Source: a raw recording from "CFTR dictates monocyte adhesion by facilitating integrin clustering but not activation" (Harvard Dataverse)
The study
The authors ask how the chloride channel CFTR, mutated in cystic fibrosis, affects monocyte adhesion and the integrins involved. Monocytes are perfused through a flow chamber, with or without the chemokine CCL2 and with 0, 10 or 50 µM CFTR inhibitor, on three experiment days.

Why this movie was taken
It is one of many short field recordings collected to compare these conditions. Here CCL2 is present and cells were treated with 50 µM inhibitor (compound and timing not recorded); no addition during the movie is recorded. The paper describes a chamber coated with P-selectin and ICAM-1. The monocytes' source is not recorded for this assay. Single-panel transmitted light with DIC-like relief, no fluorescence; integrins are not labelled. Dark bands at top or bottom appear to be channel walls. Flow is inferred to run right to left; shear stress and time since perfusion began are unknown. 512 x 512 px, about 0.97 µm per pixel (inferred); 30 raw frames, 0.1 s apart (inferred), 0 to 2.9 s, without registration or shading correction. 'Adherence' names the assay, not each cell's behaviour. Cell density varies between fields, and this excerpt is very brief.

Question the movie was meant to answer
How do monocytes in this field behave under flow with CCL2 and CFTR inhibitor: which stay in place, which move, and how?

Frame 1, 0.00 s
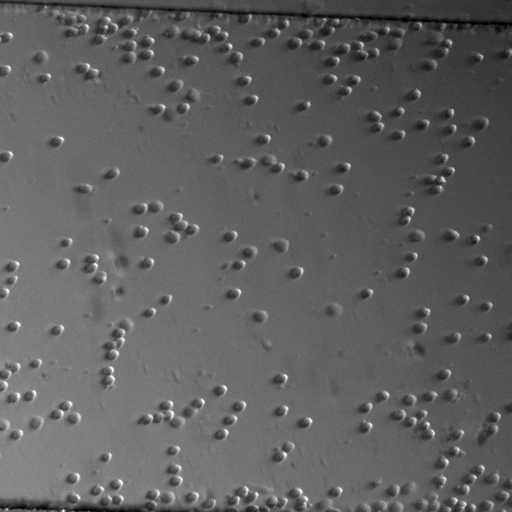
Monocytes are being carried through a chamber whose floor presents P-selectin and ICAM-1, two ligands that inflamed endothelium shows to passing leukocytes. From other work, P-selectin binds PSGL-1 on the monocyte in fast, breakable bonds that let it roll. CCL2, acting through CCR2, then signals β2 integrins such as LFA-1 and Mac-1 to take a high-affinity shape and grip ICAM-1, while α4β1 (VLA-4) has no VCAM-1 here to hold. The experiment asks whether blocking CFTR shifts that balance between rolling and firm arrest; neither integrins nor chloride flux can be seen directly.

At this moment many monocytes already lie at or near the floor, sharply focused and mostly compact and round, with little sign of the spreading that follows prolonged adhesion. Some are softer and larger in outline, probably riding slightly above the focal plane. Many sit singly, but others form pairs and short chains, which could arise if captured cells snag later arrivals or disturb flow around themselves, or simply from cell-cell sticking. Monocytes are densest along both side walls, where flow is normally slowest, so capture there may need less bond strength. One cell near the lower wall is smeared into a faint streak 30 to 40 µm long along the flow, so it is still being carried, not held. For the sharp cells, one frame cannot separate arrest from rolling; displacement over the next seconds will.

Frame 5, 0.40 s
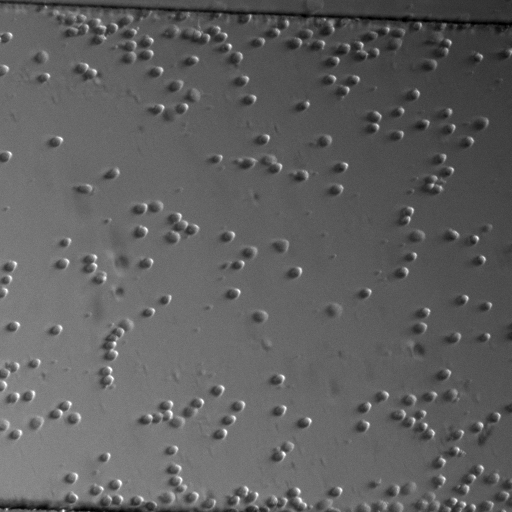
About half of the monocytes are rolling slowly and the rest hold still. Rollers typically advance 0.5 to 2 µm downstream in 0.4 s, roughly 1.5 to 6 µm/s; the walls stay still, so this is not stage drift. They prevail in mid-channel, whereas most cells along both walls do not move. Such slow travel fits P-selectin bonds with PSGL-1 breaking at the rear as new ones form ahead, possibly slowed by partly activated β2 integrin on ICAM-1, though rotation is not resolved.

One cell is captured straight from the flow. The streak near the lower wall travels about 75 µm within 0.1 to 0.2 s and stops, sharply outlined, against a short column of cells. P-selectin probably caught it, perhaps helped by contact with those neighbours.

The broader, softer monocytes stay in place, which corrects my earlier guess that they rode above the floor: they are probably flattened, firmly arrested cells, held by high-affinity integrin.

A few cells move about 10 to 20 µm in the interval. One slips about 9 µm into line between neighbours in the lower-left chain, and another leaves a cluster near the lower right. Chains therefore partly reflect rolling cells bumping into held ones. Without a control, none of this can be assigned to CFTR inhibition.

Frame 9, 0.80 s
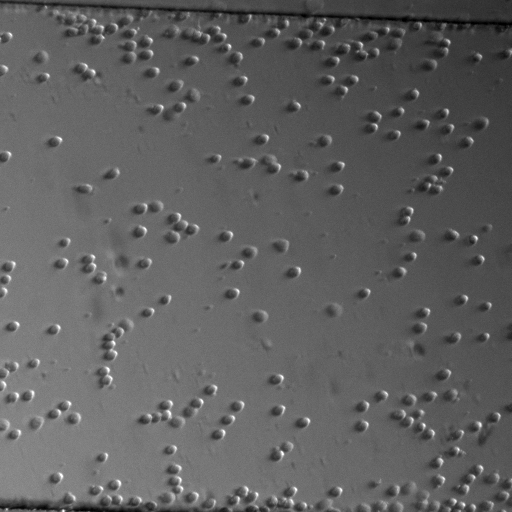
Monocyte travel is stop-and-go, as expected if a few bonds carry each rolling cell. A lone cell near the lower-left wall runs about 15 µm downstream, mostly in 0.3 s, then nearly stops. Upstream of the lower-middle cluster, another holds almost still until 0.6 s, then skips roughly 7 µm. Both briefly blur as they move. Probably P-selectin bonds at the trailing edge gave way before new ones formed, letting flow carry the cell until fresh bonds, perhaps with some help from integrin on ICAM-1, braked it again. In neutrophils rolling on P-selectin, the breaking of a single membrane tether is followed by just such a forward jump (PMC4928115), though no tether is resolved here. Some of the faster movers I described earlier may therefore be rollers caught in a skip rather than a separate population.

About half of the cells creep as before, typically 0.5 to 2 µm, including several in the lower-left chain that shift unequally, so the chain is not one rigid aggregate. The broad cells and the elongated ones remain fixed, strengthening the case for firm arrest, though tight selectin tethering cannot be excluded over 0.8 s.

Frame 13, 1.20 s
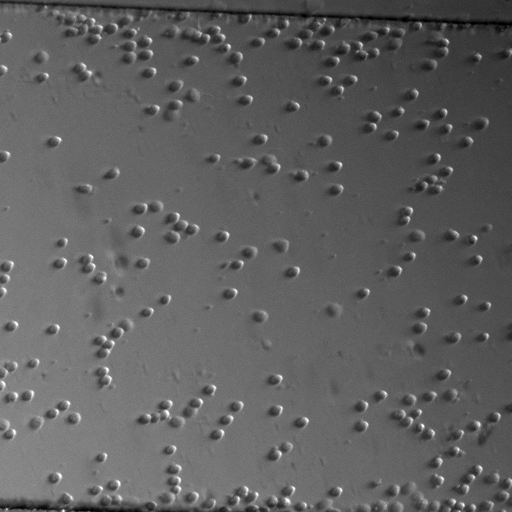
The lower-left chain now separates a held monocyte from rolling neighbours. Its middle cell stays fixed while the cell just upstream in the column, toward the chain's softer end, creeps until 1.0 s, then swings out and past it, ending about 8 µm away. On the other side another slides about 7 µm, more gradually. Both move downstream on their own, so any cell-cell contact is too weak to bind them as a unit. The held cell probably has stronger or more numerous bonds, perhaps activated integrin on ICAM-1, and deflects its neighbours around it. A similar pass occurs near the upper-left, where a compact cell shifts about 5 µm past a broad one.

Most other compact monocytes still creep, with a few reaching 4 to 5 µm. Yet several equally round cells, including one upstream of the chain and a pair near the right, barely move. Roundness therefore does not by itself mark a roller: arrest, or a long pause, can precede spreading. The broad and elongated cells remain in place.

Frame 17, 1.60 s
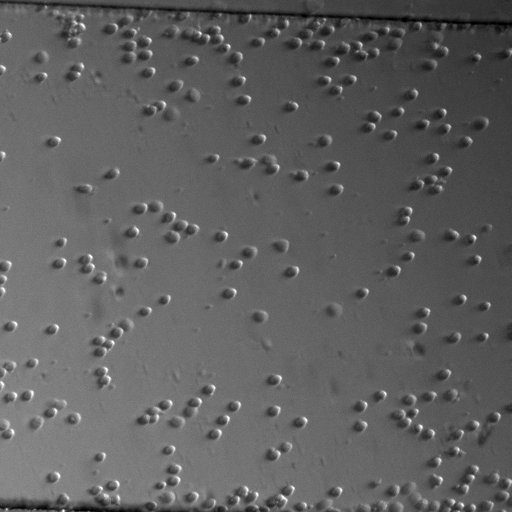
Release and recapture of rolling monocytes now show most clearly beside other cells. Near the upper left, the compact cell that was edging past a broad one breaks free, covers about 12 µm within 0.1 s, then only creeps once it reaches the next cell downstream. The broad cell stays put, again consistent with firm arrest. Such a jump suggests nearly all its P-selectin bonds failed before new ones braked it. Contact with the cell ahead may also have stopped it, by blocking or by the L-selectin–PSGL-1 capture known between leukocytes elsewhere; the two look alike here.

Against the upper-left wall several cells move almost together. Between 1.40 and 1.60 s at least two run some 15 to 17 µm and pile into the cells just downstream, turning a loose group into a tight bunch. One cell giving way may have knocked or unshielded the next. In a nearby pair, one cell overtakes its partner, travelling about 11 µm before slowing.

Near the lower wall, the cell caught from flow at the start slips out of its column and skips about 16 µm by 1.50 s, so that capture was rolling, not arrest. A lone cell also shifts about 5 µm, so crowding is not required. About half of the others creep, typically 0.5 to 2 µm.

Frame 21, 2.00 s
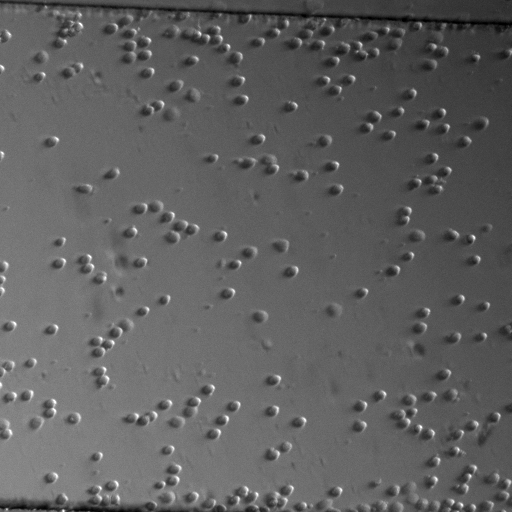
A rolling monocyte threads past held neighbours in the lower-middle cluster. The soft-edged cell on the cluster's side at 1.60 s slides only about 3 µm until 1.70 s, then skips about 15 µm in 0.1 s, passing the cells ahead, and creeps on once clear of them; the lead cell it overtook scarcely moves. Its last bonds on P-selectin probably broke there and new ones formed past the obstruction, so the cluster delays cells without capturing them permanently.

Nearer the lower-left wall the opposite happens: a blurred, moving monocyte advances about 8 µm in 0.1 s, sharpens beside another cell and hardly moves for the next 0.3 s. That fits braking by fresh selectin bonds, perhaps with integrin on ICAM-1, though contact with its neighbour could also hold it, and 0.3 s is too short to call arrest.

At the upper-left wall, one of the cells that had just run into the bunch slides on about 14 µm along its edge, more than half of it between 1.80 and 1.90 s. It stays in touch with the bunch, so contact slows it without holding it in place. About half of the other cells creep as before, and the broad ones stay fixed.

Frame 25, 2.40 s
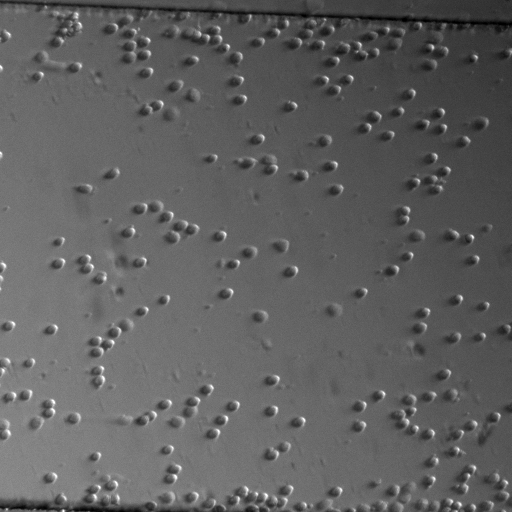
Some rolling monocytes now lose the floor entirely rather than skipping. A lone cell toward the left, previously creeping, smears into a faint downstream streak at 2.20 s and is gone from the field by 2.30 s. Near the lower wall, the small cell caught from flow at the start and skipped once since lets go again at 2.20 s, covers about 35 µm in 0.1 s and passes over or around a compact neighbour. At 2.40 s the leading cell of the lower-middle cluster and that of an upper-left pair also blur into streaks pointing downstream, while the cells behind them stay. The longer streaks span about 40 µm within a single frame, so these cells reach several hundred micrometres per second, against a few for rollers.

Probably the last P-selectin bonds broke and none re-formed at once, so near-wall flow took over. These cells therefore had too little integrin grip on ICAM-1 to stop them. Both leading cells are the ones that had earlier skipped past their neighbours, as if cells with few bonds skip first and detach later. Each of these two streaks heads toward a broad, fixed cell, but recapture is not yet visible.

About half of the other cells still creep, typically 0.5 to 2 µm. My earlier idea that fast movers are mostly brief skips was too narrow, though whether CFTR inhibition promotes release needs controls.

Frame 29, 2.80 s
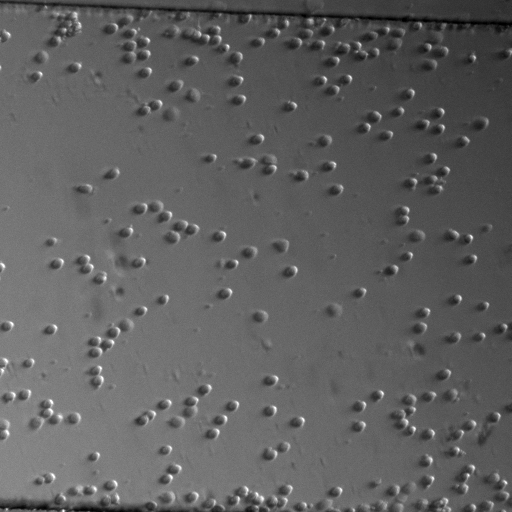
Release is not always final: two freed monocytes are caught again. The cell streaking from the lower-middle cluster reappears, sharply outlined, at 2.50 s just past the broad, fixed cell, having travelled about 60 µm, then creeps roughly 6 µm over 0.3 s toward the held cells ahead. New P-selectin bonds probably braked it, aided by slower flow beside the broad cell or brief cell-cell contact; integrin need not have engaged. So my earlier "lose the floor entirely" was too strong for this cell. The upper-left streak leaves no cell beside its broad neighbour, so that one probably escaped.

Near the lower-left wall, the small cell released at 2.20 s streaks on at 2.50 s and by 2.60 s is caught beside a compact, slowly rolling cell. It has now been captured, released and recaptured within the movie. Close by, another wall cell blurs and skips about 15 µm between 2.50 and 2.70 s. Elsewhere a lone cell skips about 5 µm in the last 0.1 s.

About half of the cells creep, typically 0.5 to 1.5 µm in 0.4 s, while the rest, including the broad ones, stay fixed. This field thus shows rolling, skipping, release, recapture and probable arrest together; CFTR's contribution cannot be judged without controls.

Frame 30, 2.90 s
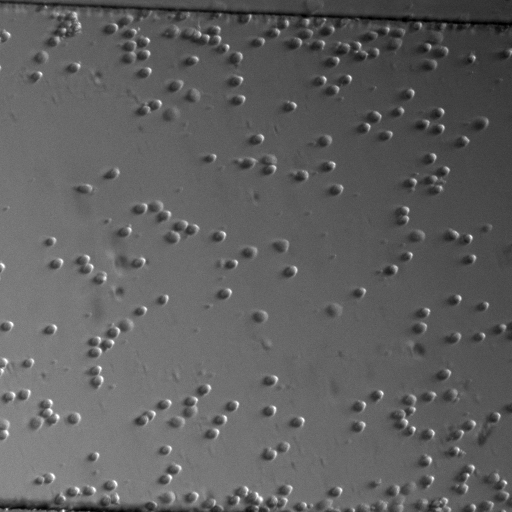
In this last 0.1 s, two rolling monocytes near the lower-left wall appear to be braking. One is the cell recaptured at 2.50 s, which lies in the chain between the column and the broad cell upstream and was slightly smeared at 2.80 s. It now looks sharp, having moved only 2 to 3 µm downstream to tuck against the column while the broad cell stays put. The second, next to the wall, had skipped shortly before; it now advances only about 1 µm and sharpens. Both are probably ending a skip as fresh P-selectin bonds form, although contact with neighbours could also slow the one in the chain.

Most other rollers shift half a micrometre or so, matching their earlier creep of a few micrometres per second, and the broad cells remain fixed. Over 2.9 s, then, slow rolling broken by skips and occasional release and recapture is shared by roughly half of the cells or a little more, and prevails in mid-channel. Some two in five do not move at all, many of them along the walls. Whether those cells are held by activated integrin on ICAM-1 needs longer recording, and whether CFTR inhibition set this balance needs controls.

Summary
Monocytes under flow are held to a P-selectin and ICAM-1 floor by two kinds of bond. In other work, fast selectin bonds support rolling, and chemokine-activated β2 integrins support arrest. Here the two behaviours were nearly balanced. From 0.00 to 2.90 s about half of the cells or slightly more crept downstream, typically at 1.5 to 5 µm/s, and prevailed in mid-channel. Some two in five stayed in place: the broad cells, a few elongated ones and many compact ones, especially along the walls.

Creep was broken by skips of about 5 to 15 µm, as at 0.6–0.8, 1.2–1.3 and 1.7–1.8 s, probably when too few bonds held the cell. Moving cells slipped past held neighbours (1.00–1.20 s), so the chains were not rigid aggregates. At 2.20–2.40 s four cells detached, most of them streaking downstream at several hundred micrometres per second. Two were recaptured, by 2.50 and 2.60 s; one left the field and another probably did. One of the recaptured cells had already been caught from flow at 0.10–0.20 s and had skipped at 1.50 s. At 2.90 s two cells were braking. The same broad cells stayed put throughout.

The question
The movie answers this partly. Behaviour is clear: comparing 0.00 with 2.90 s separates creeping compact cells from stationary broad, elongated and compact ones. Frames at 0.80 and 1.60–2.00 s show skips, 2.20–2.40 s show release, and 0.10–0.20 and 2.50–2.80 s show capture and recapture. So with CCL2 and 50 µM inhibitor, many monocytes remain bound but keep moving, which suggests their bonds often do not reach firm arrest. However, 2.9 s cannot distinguish durable arrest from a long pause, and no integrin was seen; arrest depends on integrin clustering as well as activation (PMC13685610).

Other fields of that day help a little. Without CCL2, 13 to 16% of cells stayed in place over 2.9 s (three fields, one with inhibitor). With CCL2 it was 27% in one field at 10 µM, and at 50 µM 40% here and 60% in another field. CCL2 may thus still favour holding despite the inhibitor, but cell density and time since perfusion may differ and fields vary widely. Whether the inhibitor weakened holding needs CCL2 fields without inhibitor, which were not available to compare.

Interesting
First, some round cells hold as still as the broad ones, for example a close pair toward the upstream end in the lower half of the channel. Arrest may precede spreading, or the broad cells may be a different cell type or damaged cells stuck nonspecifically. The stillness is certain over 2.9 s; the cause is not. Minutes-long recording with viability and CD14 staining, plus β2-blocking antibody, would test this.

Second, cells run together into a tight bunch beside the upper-left wall between 1.40 and 1.60 s, and it remains. Slow wall flow may let rollers pile up, or L-selectin–PSGL-1 contacts may join them. I am fairly sure of the bunching but unsure of adhesion, since one cell slid on along its edge. L-selectin blockade and a wider channel would separate these.

Third, all three cells caught from fast flow (0.10–0.20, 2.50 and 2.60 s) stop beside another cell, not always a held one. Neighbours might create sheltered sites or offer contacts for capture, but three events in a crowded field could be chance. Mapping many recaptures against neighbour positions, with beads to measure local flow, would test it.

